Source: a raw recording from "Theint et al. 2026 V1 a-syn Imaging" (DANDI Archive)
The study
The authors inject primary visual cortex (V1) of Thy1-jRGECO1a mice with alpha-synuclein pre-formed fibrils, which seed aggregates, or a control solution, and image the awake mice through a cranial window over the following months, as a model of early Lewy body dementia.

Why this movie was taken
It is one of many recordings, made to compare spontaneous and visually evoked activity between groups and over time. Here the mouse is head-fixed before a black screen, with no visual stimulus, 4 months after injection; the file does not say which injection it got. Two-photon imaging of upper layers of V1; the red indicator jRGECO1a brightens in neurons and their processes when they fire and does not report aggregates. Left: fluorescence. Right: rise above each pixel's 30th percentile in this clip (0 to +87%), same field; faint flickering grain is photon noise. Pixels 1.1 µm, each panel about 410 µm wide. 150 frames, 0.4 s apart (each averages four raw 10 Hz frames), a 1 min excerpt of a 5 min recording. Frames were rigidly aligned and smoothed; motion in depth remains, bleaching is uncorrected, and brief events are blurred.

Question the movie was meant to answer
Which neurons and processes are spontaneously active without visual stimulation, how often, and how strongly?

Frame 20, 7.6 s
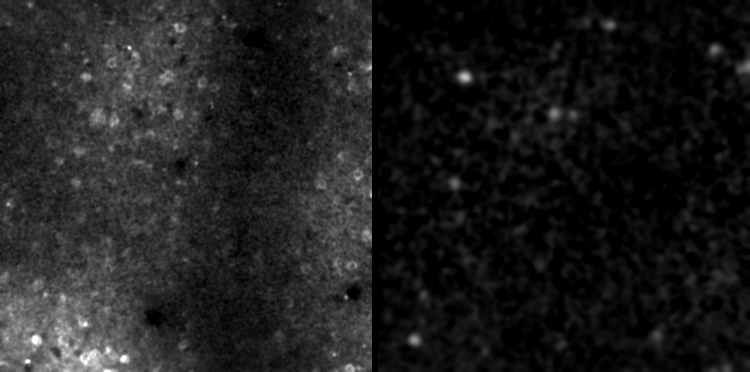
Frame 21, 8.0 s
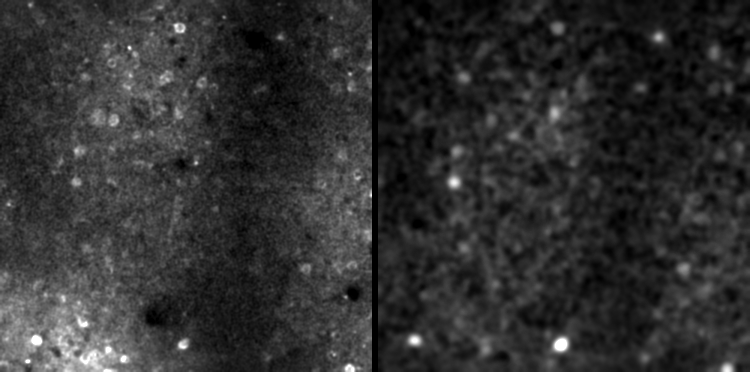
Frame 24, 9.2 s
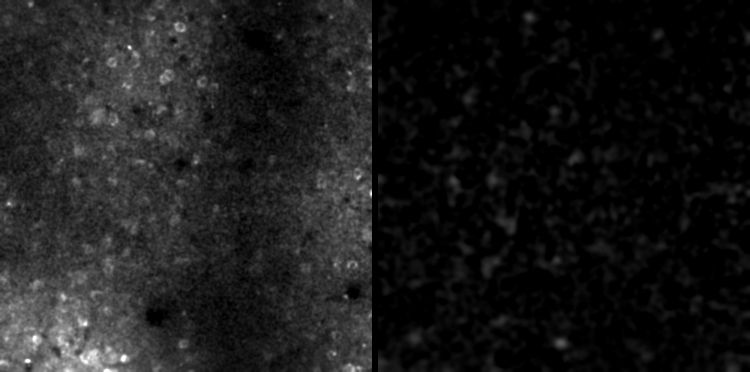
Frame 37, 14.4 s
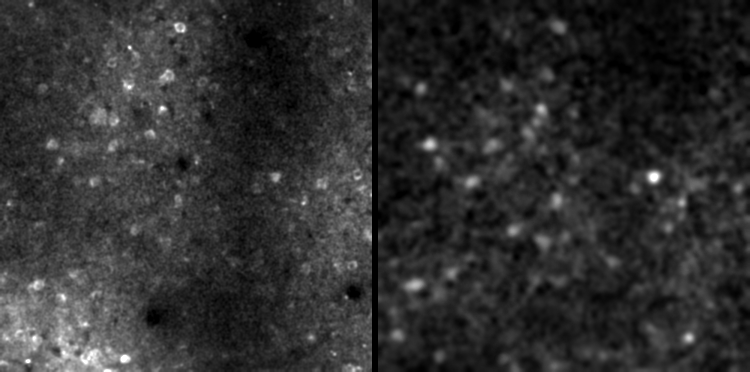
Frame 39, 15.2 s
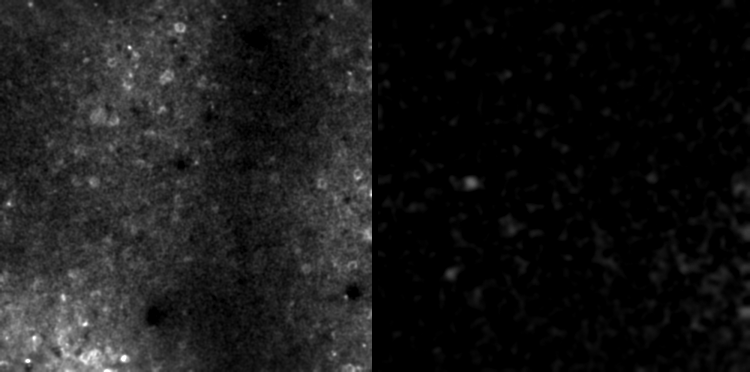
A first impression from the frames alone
A filled soma brightens mainly in network lulls. Frames: this soma is among the very few sites raised at 4.8, 10.0, 18.8, 25.2, 37.2, 38.0 and 50.8 s, when neuropil is at or below baseline. The notes record plateaus of two seconds or more (4.0-6.4 and 37.2-39.2 s) and drops as neuropil recovers near 3.6 and 42 s. Knowledge: a signal that halves in under 0.2 s needs continued calcium entry to stay up this long. Inference: the cell may fire in anti-phase to the population, for example released from inhibition when the network is quiet, or it may be an unusual or unhealthy cell with slow calcium handling. The main rival is axial motion. A bright compact body could come into focus in the same depth shift that dims the rest of the field. The inverse relation is also not exclusive, since the soma is still up at 27.2 and 38.8 s while other cells fire.

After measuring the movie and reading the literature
A few cortical neurons fire during network lulls
In the visual cortex of one mouse before a black screen, one bright neuron fired mostly when its neighbours were quiet, and five of its eight scattered partner cells were already among the seven most lull-prone of 175 cells in a recording two months earlier.

The decisive tests of cause could not be run: there is no running, pupil or depth record, and the soma lies off frame in the only other movie of this field. What follows is what one mouse shows.

Most neurons here rise and fall with the surrounding neuropil. One bright soma of 197 active sites does clearly the opposite. It correlates at -0.44 with the rest of the field, lower than any circularly shifted version of itself, in both halves of the minute. It is raised in 57% of the quietest fifth of frames and 16% of the busiest. The first reader's observation stands, with qualifications: two long lulls carry much of it (r is -0.20 without them, p about 0.01), and the cell sometimes fires with others.

The main worry was focus. Static specks do not brighten with the soma, and its signal rises faster than it falls, as calcium does. Vessel holes and lateral shift show no dependence. One model with structural components cancels the relation, but its main component is field brightness itself. A small depth contribution cannot be excluded.

The soma has company. Eight somata up to 349 pixels away tend to fire with it, also when the field is regressed out. This allowed an independent test. The movie two months earlier shows the same field, shifted. Chosen only from the later movie, five of the eight partners rank 1, 3, 4, 5 and 7 of 175 sites for opposition to the field; the other three rank 34 to 55. The eight fire together more than random, equally negative or equally bright sets, and choosing partners without the long lulls gives nearly the same cells. Coupling to the field is conserved across all sites (rho 0.66, against 0.11 for misplaced positions). Against this, without neuropil subtraction only three partners are truly negative at two months, and three other usable movies contain no such cells. The claim covers one mouse.

The simplest biology, inferred and untested, is brain state. In darkness 10% of layer 2/3 excitatory cells of V1 fire less during running (PMC5030095). The nearest known result is that running coupling, including negative coupling, is stable over two weeks in single V1 cells (PMC5289925); spontaneous ensembles last up to 46 days (PMC8376248). What is left is a handful of mutually active, lull-prone cells keeping that identity for two months. Local disinhibition remains possible; an unhealthy cell alone does not explain the partners. Injection is unknown, and the source preprint could not be read.

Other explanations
1. AXIAL MOTION or focus (about 5%). For: the second plateau overlaps poor template match (frames 97-103). Against: 14 static specks keep their brightness when the soma is up (median ratio 0.98, range 0.90-1.10; the saturated one nearby 1.03, r=+0.24 with the soma). Vessel-hole brightness is unrelated to the soma once local brightness is removed (|r| up to 0.09). Lateral shift r -0.05 to 0.07, template match -0.17; worst frames include soma-on and soma-off. Positive control: template match falls with lateral shift (r=-0.47). Counter-measurement: a model with structure components cancels the relation (partial r 0.07), but its first component is field brightness (r=0.71), so I read it as over-control. No z-stack, so not closed.
2. PROCESSING. Averaging four raw frames only blurs time; rigid alignment does not alter relative brightness; the excerpt could favour two long lulls (r -0.20 without them, p about 0.01). The per-pixel baseline is a constant. Display clipping hides the core but the unclipped panel agrees. Neuropil subtraction does create negative values: the raw figures are given for that reason. None predicts the same partner cells in a second recording.
3. DETECTOR artefact around a bright body (<3%). The relation holds beyond 150 px (-0.39) and in other rows (-0.49) as well as its own (-0.45).
4. UNHEALTHY CELL (about 10% as whole explanation). For: bright, filled, above 20% for 32% of the time. Against: fast repeated events, partners. High expression may explain the filled look.
5. RELEASE FROM LOCAL INHIBITION without behavioural change (about 20%). Compatible; not separable.
6. LABELLED INTERNEURON (about 5%). Cell type unknown.
7. CHANCE (<3%). Nulls; repeat at 2 months.

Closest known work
PMC5289925 (Ranson 2017, passages opened), nearest: mouse V1 excitatory cells have locomotion correlations from -0.30 to 0.81, stable over 14 days (r=0.64). Same: lasting, cell-specific coupling with a negative end. Left as new: coupling to population lulls, mutual co-activity of the negative cells, and a two-month span, in one mouse.
PMC8376248 (Perez-Ortega 2021, passages opened): spontaneous V1 layer 2/3 ensembles up to 46 days; supplements show a negatively locomotion-correlated cell and ensemble-locomotion correlations across days. The passages read name no ensemble opposed to the population.
PMC5030095 (eLife 2016, passages opened): 10% of excitatory layer 2/3 V1 cells fire less during locomotion in darkness. Likely cause; no partner group or months-long tracking.
PMC11015011 (Nat Commun 2024, passages opened): offsembles inactivated while onsembles fire; stimulus-defined.
PMC7224697, PMC13171287 (search openings only): population coupling, soloists and choristers.

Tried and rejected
Structural principal components: removed the relation, but the first component is field brightness.
Vessel-to-surround contrast: r 0.02-0.48 with the soma, but -0.50 to -0.81 with the field; partialled hole brightness shows nothing.
Derivative skew of partners: like other cells in the later movie (0.22 vs 0.23), so their kinetics do not test motion.
1-month registration: peak 0.109 vs background 0.092, not accepted.
This soma at 2 months: predicted y=381 of 372 rows.
Onset-triggered field dip: p=0.054, not claimed.
Full 5 min and raw 10 Hz trace, z-stack, pupil or running: not available.
Synuclein link: injection unknown, not testable.
Last literature search (interneurons): no searches left.

